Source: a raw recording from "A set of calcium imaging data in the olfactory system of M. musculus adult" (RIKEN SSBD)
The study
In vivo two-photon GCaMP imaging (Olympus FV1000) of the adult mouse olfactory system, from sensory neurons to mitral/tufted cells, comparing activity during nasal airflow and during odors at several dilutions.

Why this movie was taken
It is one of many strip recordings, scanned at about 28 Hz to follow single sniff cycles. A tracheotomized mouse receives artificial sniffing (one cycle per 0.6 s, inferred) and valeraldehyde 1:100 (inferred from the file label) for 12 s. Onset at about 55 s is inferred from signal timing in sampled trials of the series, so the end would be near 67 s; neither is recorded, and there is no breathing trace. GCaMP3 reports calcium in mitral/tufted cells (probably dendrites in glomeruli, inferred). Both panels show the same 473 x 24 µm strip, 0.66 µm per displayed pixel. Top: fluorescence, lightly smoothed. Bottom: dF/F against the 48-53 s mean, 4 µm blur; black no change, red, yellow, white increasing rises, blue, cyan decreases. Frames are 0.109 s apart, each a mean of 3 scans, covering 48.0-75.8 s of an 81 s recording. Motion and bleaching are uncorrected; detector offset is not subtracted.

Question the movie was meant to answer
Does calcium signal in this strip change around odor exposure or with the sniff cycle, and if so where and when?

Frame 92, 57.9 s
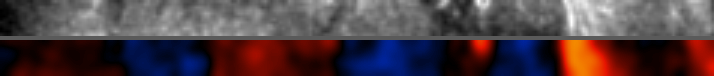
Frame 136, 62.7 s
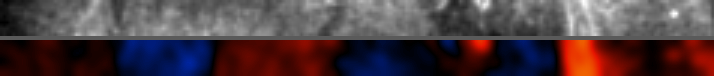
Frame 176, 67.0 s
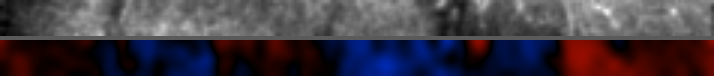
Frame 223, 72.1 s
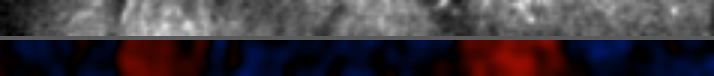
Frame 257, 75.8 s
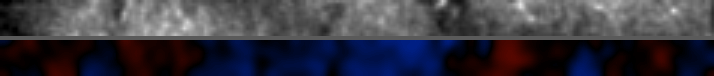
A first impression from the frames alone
Two-stage rebound: suppression ends within about 0.2 s of odor offset, but the overshoot peaks about 1.5 s later and fades at different rates. Both regions are below their means at 67.0 s. The notes put their baseline crossing at 67.1-67.2 s and their peak of about 16-19% near 68.5-68.6 s. In the 67.8 s frame the second glomerulus is still a patchwork around zero, and by 68.6 s it is clearly raised within sharp borders. Simple removal of inhibition or return of sensory drive should peak within one or two airflow cycles, and GCaMP3 decay is too fast to explain a peak this late. A slower process is likely, for example recovery from presynaptic GABA-B inhibition, T-type or persistent-current rebound in external tufted and mitral cells, or odor leaving the nose slowly. By 75.8 s the second glomerulus is near zero while the neuropil before the bundle is still raised, so the decay is set locally. The pattern is seen; the mechanism is inference.

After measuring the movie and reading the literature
Silenced smell clusters overshoot after the odor leaves
Two spots in one mouse's smell center that were quieted by an odor rose above their starting level within about one to two seconds of the odor ending, in all four repeats; one faded back within about seven seconds while the other stayed raised.

The tests that would fix the cause could not be run: there is no trial without odor, no other dilution or duration, no sensory-axon imaging and no drug. What follows is therefore a description, with mechanism inferred.

Valeraldehyde excites some parts of this strip and quiets others. When it ends, two of two quieted regions rise above their starting level in four of four trials: the second glomerulus from -6 to -11% up to +3 to +12%, the region before the bright bundle from -6 to -8% up to +8 to +12%. All quarters of both quieted regions do so, and baseline fluctuations on the same time scale stay below 3%. Neighboring regions drift down, displacement from late odor to rebound is small, and no frames repeat. Three-scan averaging and blur smooth the signal but cannot turn a decrease into an increase; detector offset affects only its size.

The claimed two stages are not established. The printed delay rests on single frames carrying a 0.6 s sniff ripple on a broad plateau, with peaks between 67.9 and 71.0 s. A single relaxation fits, but simulated two-stage signals were missed too, so the question is open. My first argument, that the rise mirrors the bundle's decay, also failed its control: both kinds of simulated signal mirror it equally well.

One result favors the first reader. The second glomerulus rises more slowly than the bundle decays, and more slowly than the other region, in four of four trials at every offset time assumed. The bundle is not a clean clock for odor leaving, because another excited region decays more slowly still, so a slow local process and slow clearance both remain possible.

Fading differs in four of four trials: by 73.4-75.8 s the second glomerulus is within 3% of baseline and the other region still 5-7% up.

Odor cuts the sniff-locked modulation by half or more, and it largely returns within about two sniffs. It then settles below baseline in the second glomerulus and above it in the other region, four of four each. The overshoot is mostly tonic, though part may be airflow-locked in the second region.

Presynaptic GABA-B recovery is weakened by published M/T suppression that survives GABA-B block (PMC8578712). A sensory-neuron origin stays open (PMC8059884). Overshoot did not follow suppression depth across four trials.

The nearest known result is rebound firing in 4 of 7 odor-inhibited juxtaglomerular neurons (PMC3578271). What remains new is the regional M/T signal and its differing fade, in one field at one dilution. The source paper was not readable.

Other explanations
These overlap, so probabilities need not sum to 100.
1. A slow process with its own clock in G2 (first reader): about 35%. For: G2 tau longer than bundle and NP in 4 of 4 trials; slow onset of G2 suppression (tau at least 1.55 s, at fit bound). Against: slow odor clearance is not excluded, since G3 also decays slowly; two-stage fit not preferred, underpowered. For NP, about 15%: tau above the bundle at fixed offset in nearly all comparisons but 0.5 vs 0.45 s with free offset. GABA-B presynaptic recovery specifically is disfavored, because M/T calcium suppression persisted under CGP35348 (PMC8578712).
2. Concealed excitation outlasting inhibition: about 25%. For: blocking glutamate receptors removed suppressive M/T responses and left a slow tonic increase (PMC8578712). Against: NP stays up over 8 s, long after the bundle is at or below baseline.
3. Sensory neurons suppressed by odor and rebounding on washout: about 25%. For: suppressive M/T calcium responses nearly always come with suppressed glutamate (PMC8059884). No axon data here.
4. Rebound proportional to suppression: not supported; deepest G2 suppression (trial 19, -10.8) has less overshoot than trial 17 (-8.1, +12.0). n=4, one dose, so weak.
5. Motion, bleaching, display, averaging: below 5%.

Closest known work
Nearest, PMC3578271 (passages opened): juxtaglomerular neurons inhibited by odor resumed firing rapidly and 4 of 7 rebounded above the prestimulus rate; separate OFF cells also described. Same: odor suppression then overshoot at offset. Differs: single juxtaglomerular cells and typical 2 s pulses. Left as new: the overshoot across whole regions of M/T signal (inferred label), its region-specific fade, and the separation of sniff-locked from tonic signal.
PMC8578712 (passages opened): M/T suppression survives GABA-B block and becomes a slow tonic rise under APV+NBQX; no offset rebound in the passages read.
PMC8059884 (passages opened): suppressive M/T calcium responses matched by suppressed glutamate; cites Balu and Strowbridge 2007 on mitral rebound discharge (title only seen).
PMC3610170 (passages opened): apparent offset responses in awake mice can come from sniff bursts; less likely under artificial sniffing, whose rhythm stays at 0.599 s here.
PMC13116878 (passages opened): basal glomerular activity allows graded decreases. Opened, no match for rebound or offset terms: PMC11908152, PMC4219419.

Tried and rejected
Two-stage fit: not preferred, but synthetic control showed little power. Mirror fit to bundle: withdrawn as evidence, since it does not separate one from two stages. G4 as negative control: withdrawn. Per-trial fits with free fade: hit bounds. Pixel-wise suppression vs rebound correlation: inconsistent sign and confounded by brightness. Scaling with suppression depth: not seen, n=4. Drift, bleaching, motion: rejected as cause.

